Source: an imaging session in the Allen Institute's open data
# Running and rest in layer 2/3: the background changes, the busiest cells stay the same

This mouse ran for the first five minutes of visual stimulation and then sat almost still for 53 minutes. While it ran, stripes drifted across the whole screen, and the excitatory cells of its primary visual cortex were remarkably quiet. They were active 1.3% of the time, less than the 1.7% they reached later when the resting mouse faced a blank screen. On the occasional blank trial, the running circuit was quieter still. Then the stripes shrank to a small patch. The mouse happened to keep running for another 20 seconds, and almost seven times as many cells responded on each trial.

Running is usually described as turning up the gain of visual cortex. Here it went with a lower background of activity, while the strongest full-screen responses hardly changed. Behind that lay a very stable arrangement: each kind of stimulus had its own small set of busy cells, mixed together in the same piece of tissue.

## The circuit and the experiment

Layer 2/3 of the primary visual cortex (V1) receives visual signals from layer 4 and the thalamus and passes them to higher visual areas. Each of its excitatory cells is driven from a small region of the scene, its receptive field. Pattern outside that region usually weakens the response. This effect, surround suppression, makes a local feature stand out against a uniform texture. Other work links it partly to inhibitory cells containing somatostatin, which are themselves inhibited by cells containing the peptide VIP. Both types change their activity when a mouse runs.

The recording comes from the Allen Institute's V1 Deep Dive. A 20-week-old male mouse, head-fixed and free to run, watched a screen with no task. Its excitatory cells made the calcium indicator GCaMP6s, which brightens when a cell fires. Six planes, 146 to 226 µm deep and about 400 µm wide, were each imaged six times a second. They held 1,627 cell outlines, or 1,193 cells once those seen more than once were counted once. No inhibitory cells were recorded.

The mouse saw two-second drifting gratings, either filling the screen or confined to a 30° patch. It also saw flashed light and dark spots, photographs, a two-minute film shown eight times, and five minutes of grey. The gratings, spots and film each came in two blocks, roughly 20 to 45 minutes apart.

The basic responses were ordinary. In any one grating block, 17 to 25% of cells were tuned to orientation. Spots revealed a receptive field in 14%, and two thirds of those fields were centred inside the patch. The photographs were told apart by 18% of cells. The film was followed above chance by 76%, though only 24% followed it well, with a correlation above 0.2 between showings.

## Running and stimulus size

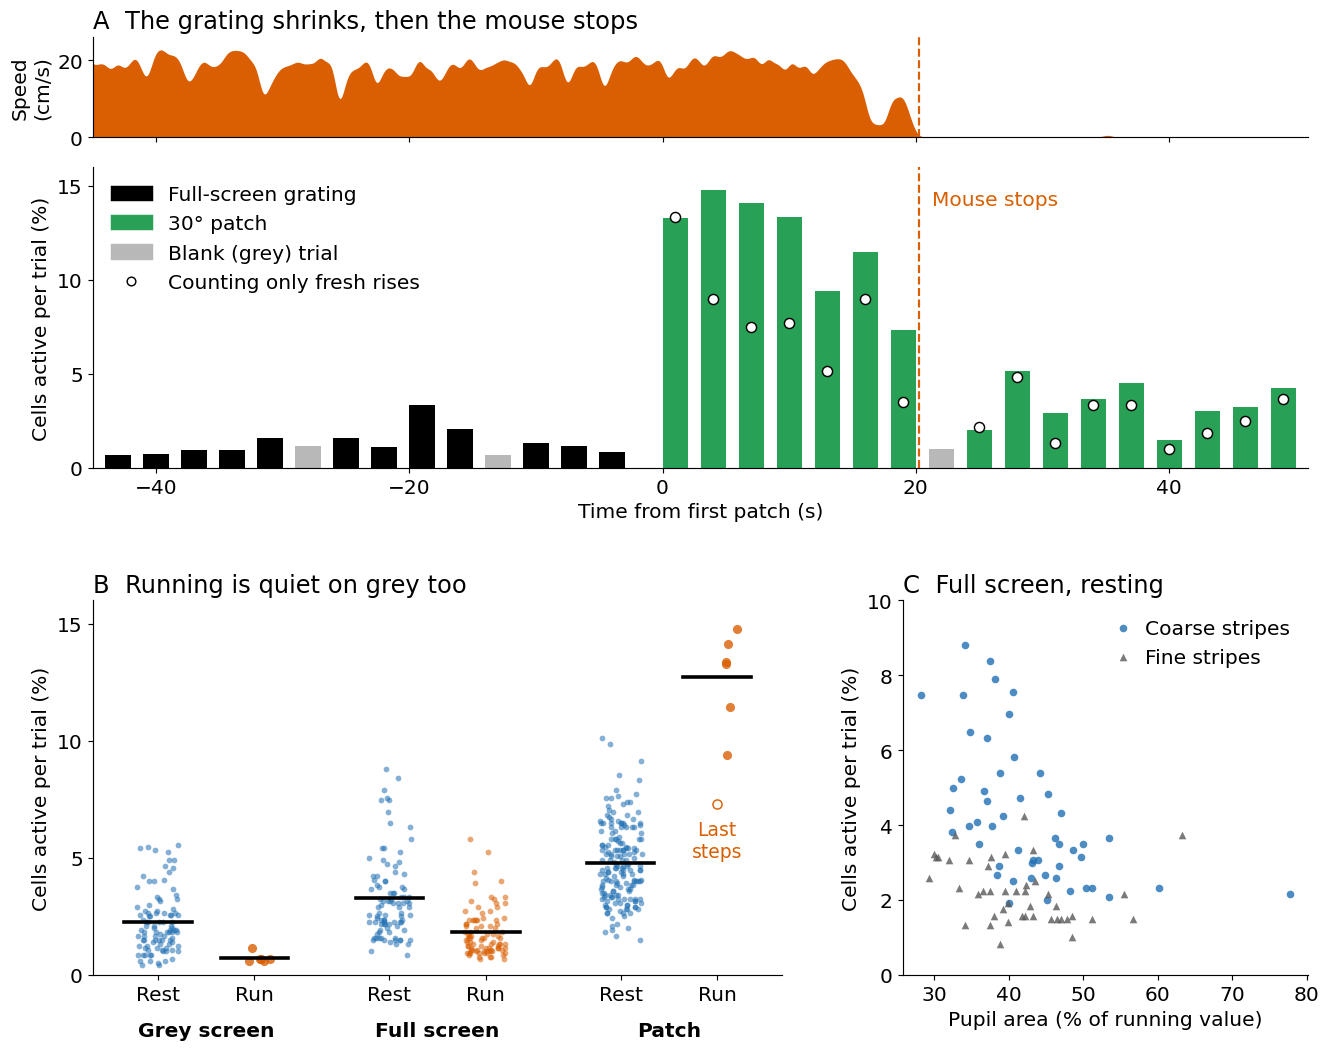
**1. The running circuit was quiet, with or without full-screen gratings.** Call a cell active on a trial when its mean signal exceeds three times its noise, after the glow of surrounding tissue is removed. While the mouse ran, at about 16 cm/s, 1.9% of cells, about 22 in all, were active during a full-screen grating. At rest the figure was 3.6% (panel B). The gap held for coarse stripes (2.4% against 4.7%) and fine ones (1.4% against 2.4%).

Most of that gap needed no grating. On six blank trials during running only 0.7% of cells were active, against about 2% on grey at rest. The gratings therefore raised activity in both states, by one to two cells in a hundred. What differed most was the background.

The time course changed too. The neuropil, the mesh of axons and dendrites between cell bodies, began to brighten within one imaging frame of grating onset in the running mouse and peaked at half a second. By the end of the grating it had fallen to about a third of that peak. At rest it still held 79%. The best-driven cell bodies stayed bright throughout in both states.

The two blocks were 44 minutes apart, so time could be posing as running. The resting block offers a separate test, because the pupil, an index of arousal, widened and narrowed while the mouse sat still. Full-screen gratings activated 4.4% of cells in the third of trials with the smallest pupil and 2.8% in the third with the largest. Allowing for stripe width, the rank correlation was −0.54 (panel C), stronger than any obtained by sliding the pupil record in time. Arousal without running therefore pointed the same way. The size of the running effect is less secure than its sign: a measure that counts only large, fast calcium transients put the drop nearer a tenth than a half.

**2. The first small patches broke the quiet.** The first six patches activated 12.6% of cells each, against 1.5% for the last ten full-screen gratings (panel A). Speed and pupil size were much the same across the switch. These six trials recruited 454 different cells, two thirds of which had not been active on any of the 90 full-screen trials before.

A seventh patch, shown during the mouse's last steps, activated about 7%. The next six activated 3.1%, and the average for all resting patches was 4.8%. The patch thus beat the full screen by a factor of 1.3 at rest and 6.8 on the six running trials. Stricter removal of neuropil left the pattern intact.

Six trials are thin evidence, and they were also the first patches of the day. The response was already fading while the mouse ran at full speed. Counting only fresh rises, since the indicator's glow outlasts a trial, it fell from 13% of cells on the first patch to 5% on the fifth, before a rebound that coincided with a large eye movement. Other fresh starts also drove this circuit hard. When a loop of twelve photographs began after five minutes of grey, its first pass activated 20% of cells and its second only 5%. Five minutes of full-screen gratings may also have fatigued the suppressive surround. On the other hand, the first six full-screen gratings, also new and also seen while running, reached only 3.8%. Later arousals gave mixed evidence. One, with a few steps and a wide pupil, lifted the patch response to 10%, while another with a similar pupil gave only 5.5%. Across resting trials, pupil size had no steady relation to patch responses.

Published results on excitatory cells mostly point the other way. Ayaz and colleagues (2013, Current Biology) found that running weakens surround suppression in deeper layers of V1. Dipoppa and colleagues (2018, Neuron) found that running slightly raised the responses of superficial pyramidal cells to both small and large gratings. In that study running also boosted somatostatin cells when gratings were large, and VIP cells when they were small, which could favour a patch over a full screen. That is a guess here, and a loose fit, since their small gratings were only 5° wide. The length of the run may matter as well, since V1 depolarises when running starts and hyperpolarises as it continues (Shimaoka and colleagues, 2018, Cell Reports).

## What survives the quiet

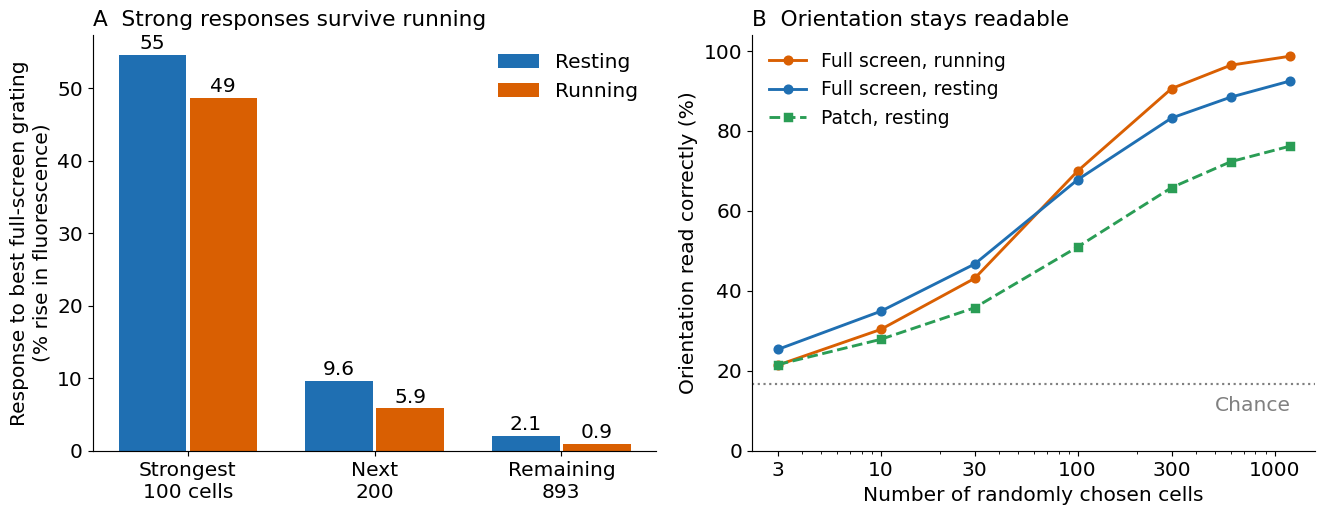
**3. The strong responders kept working, and orientation stayed just as readable.** Responses did not all shrink equally. The 100 cells that responded best to full-screen gratings kept 89% of their resting response during running, measured on trials not used to choose them. The next 200 kept 61%, and the rest kept about 40% of a tiny signal that included their background activity (panel A). Preferences barely moved. Of 155 cells tuned in both states, 135 preferred the same one of six orientations. This also argues against the cells simply slipping out of focus during running.

The thinned population was enough. A linear readout named the orientation of a held-out trial correctly 99% of the time during running and 92% at rest, where chance is 17%. The running advantage reversed with another measure of activity (94% against 97%), so the safe conclusion is similar information from fewer active cells. A readout trained in one state was about 97% correct in the other.

The information was concentrated. A hundred random cells gave about 70% correct in both states, and 300 gave 83 to 91% (panel B). Just ten well-chosen cells, picked on separate trials, gave 91% during running and 84% at rest. Patches at rest activated more cells than the full screen yet were read less well, at 74 to 78%. The film needed many cells too: the whole population identified which of its 120 seconds was playing 53% of the time, and 100 random cells managed 31%.

One explanation for the thinning is a higher effective firing threshold. Extra inhibition, or the loss of background excitation, would silence cells that barely reach threshold while costing strongly driven cells little. A downstream area listening to the strong cells would hardly need to know whether the mouse was running.

## The resting circuit surges

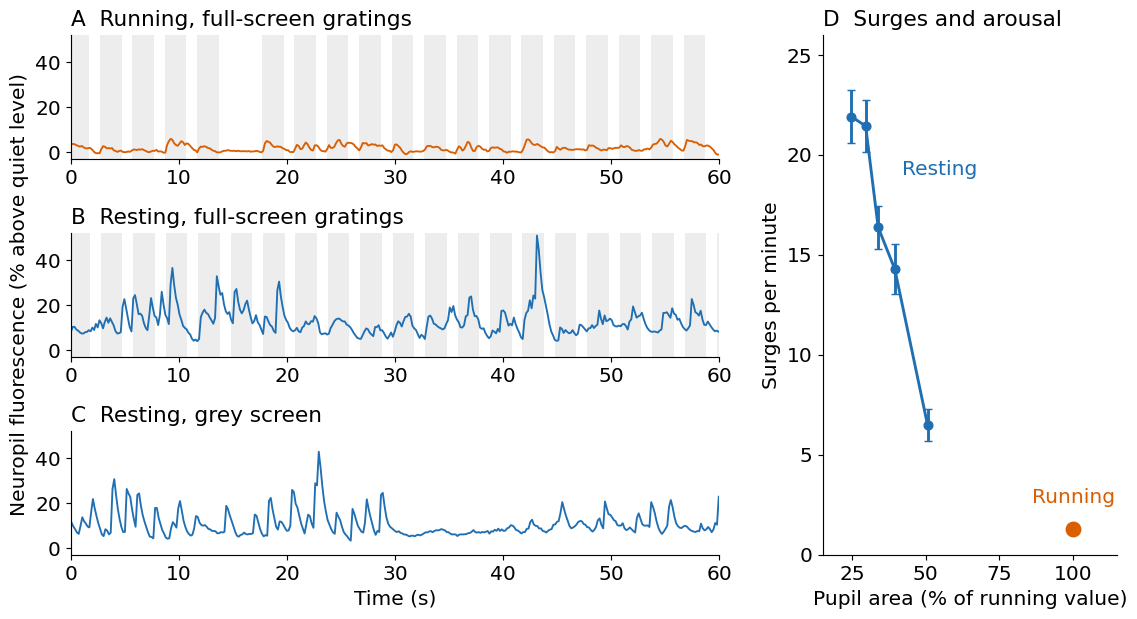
**4. At rest, brief surges swept the neuropil but fired few cell bodies.** With only grey on the screen, the neuropil brightened abruptly about 18 times a minute, counting rises of at least 8% within half a second. The typical surge was a 12% rise and was over in about a second. Surges came in trains, with a median gap of 2.1 seconds and lulls of up to 17 seconds. Opposite corners of the field rose and fell together, with a correlation of 0.93. Yet only about 1 to 3% of cell bodies gave a detectable transient in a surge, depending on how strictly the surrounding glow was discounted.

Arousal tracked them. Across the resting period, surges fell from 22 a minute when the pupil was smallest to 6.5 when it was largest (panel D), and the relation held within most stimulus blocks, though only weakly on grey. Full-screen gratings were accompanied by 13 surges a minute at rest and 1.3 during running (panels A and B; shading marks the gratings). The few during running all came at grating onsets. The surges are unlikely to be movement artefacts, since they filled the stillest periods and vanished when the animal moved most.

Surges may contribute to the first finding. Resting full-screen trials that contained a surge activated 4.7% of cells. Those without one activated 2.5%, although they also included more of the weaker, fine gratings. With surge trials left out, the link to pupil size was no longer significant. Arousal may therefore remove a shared drive that helps weakly driven cells over threshold. But a strong visual response can itself count as a surge, and on grey about 2% of cells were active in trial-length stretches with or without one.

The surges resemble the synchronous fluctuations known from quiet or drowsy cortex, and probably reflect widely shared input that leaves most cells below detectable firing. Related indicator mouse lines can produce epileptiform events that also show mainly in neuropil, although those are typically absent from visual cortex (Steinmetz and colleagues, 2017, eNeuro). Without an electrical recording, that possibility cannot be excluded.

## Different stimuli, different cells

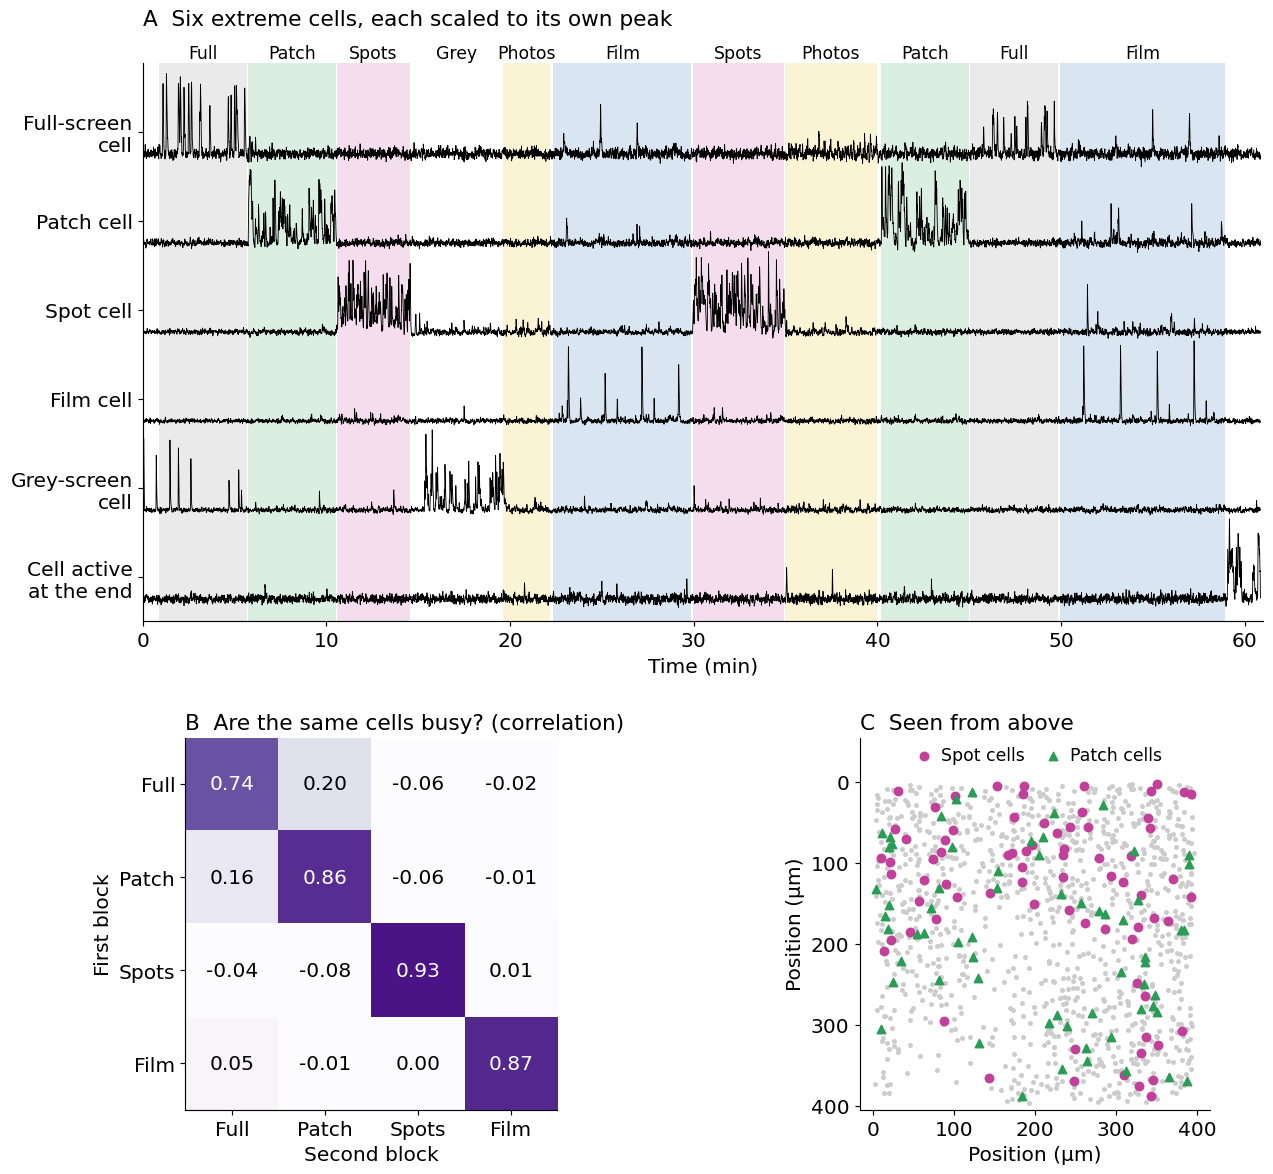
**5. Each kind of stimulus had its own lasting set of busy cells.** How much of the time a cell was active in one block predicted its activity in the other block of the same kind very well. The correlation across cells was 0.93 for spots, 0.87 for the film and 0.86 for patches. For full-screen gratings it was 0.74, despite the change from running to rest. Between these kinds of stimulus it lay between −0.08 and 0.20 (panel B). Shrinking a grating changed which cells were busy far more than stopping the mouse did.

Spots and patches make the sharpest contrast, because spots also fell where the patch did. In the first blocks, 75 cells strongly favoured spots and 63 strongly favoured patches. In the second blocks, which played no part in choosing them, the spot cells were active 28% of the time during spots and 1.4% during patches. The patch cells did the reverse, at 25% during patches and 1.4% during spots. Of the spot cells, 62 had a measurable receptive field, typically centred inside the patch that they ignored. The receptive fields mapped with spots therefore describe a particular minority of this circuit.

These sets are the extremes of a continuum, and the codes do overlap. Ranking cells, which gives the busiest less weight, lowered the full-screen correlation to 0.4 and raised those between kinds to as much as 0.25, or 0.4 between spots and photographs. A readout trained on full-screen gratings still named the orientation of patches on 66 to 82% of trials. The probable mechanism is narrow selectivity for size, motion and timing, sharpened by a high threshold. Spot cells may need a small, abrupt change and be suppressed even by a 30° grating. Patch cells may need sustained motion that ends near the edge of their receptive field. Neither idea was tested directly.

**6. A few cells were close to all-or-none.** Panel A shows six extreme cells. One spot cell was active for 86% and 79% of the two spot blocks, and for under 0.5% of every grating block. The most reliable film cell peaked at the same moment of the film, to within half a second, on all eight showings over 35 minutes.

Two others favoured the absence of pattern. One was active for 42% of the grey period and for at most about 6% of any grating, spot or film block. Another was active only 0.4% of the time through nearly an hour of stimuli, and then for half of the last 100 seconds, after the stimuli had ended. Nearly 30 otherwise quiet cells became busy then. The pupil's area grew about fivefold, which suggests that the screen had gone dark. These cells may be held down by contrast or by light, but each condition had only one long showing. A cell that looks nearly silent for an hour may simply not have met its stimulus.

## Neighbours

**7. Position predicted where a cell looked, but hardly what it preferred.** Receptive fields shifted horizontally by about 7° per 100 µm of cortex, with about 9° of scatter around that map. Beyond this, neighbours were scarcely more alike than distant cells. Among 449 cells that followed the film, the responses of pairs 15 to 60 µm apart correlated at 0.034, and those of pairs more than 300 µm apart at 0.035. A cell's own response, averaged over four showings, matched the other four at 0.72. Shared trial-to-trial fluctuations were also nearly flat with distance, at 0.028 for close pairs and 0.026 for far ones.

Preferred orientations of neighbours differed by 43 to 46° on average, as expected from random mixing. Spot cells were commoner in one half of the field, but locally they were interleaved with patch cells (panel C): the nearest such cell was of the same kind about half the time, close to chance. This fits the known fine-scale mixing of preferences in mouse V1, and suggests that a cell's selectivity comes from its particular connections.

Deeper cells were less often tuned. During running, 26% of cells in the upper three planes were tuned to full-screen orientation, against 15% in the lower three. At rest the figures were 30% and 21%. Reliable film responses also declined, from 27% to 22%. Weaker detection at depth could contribute, and the direction is provisional, because one of the session's records lists the depths in reverse order.

## What this session adds

The firmest result is that this piece of layer 2/3 divides stimuli among small, stable, intermingled sets of cells, and that the best grating cells carry the same orientation message whether the mouse runs or rests. What differed between states was mostly what surrounded that message: the background activity, the shared surges and the fringe of weak responders. The most intriguing result, the burst of activity when the grating shrank, rests on one run by one mouse and on its first few patch trials. Interleaving large and small gratings across many runs, while recording somatostatin cells, would show whether running or newness released the circuit.

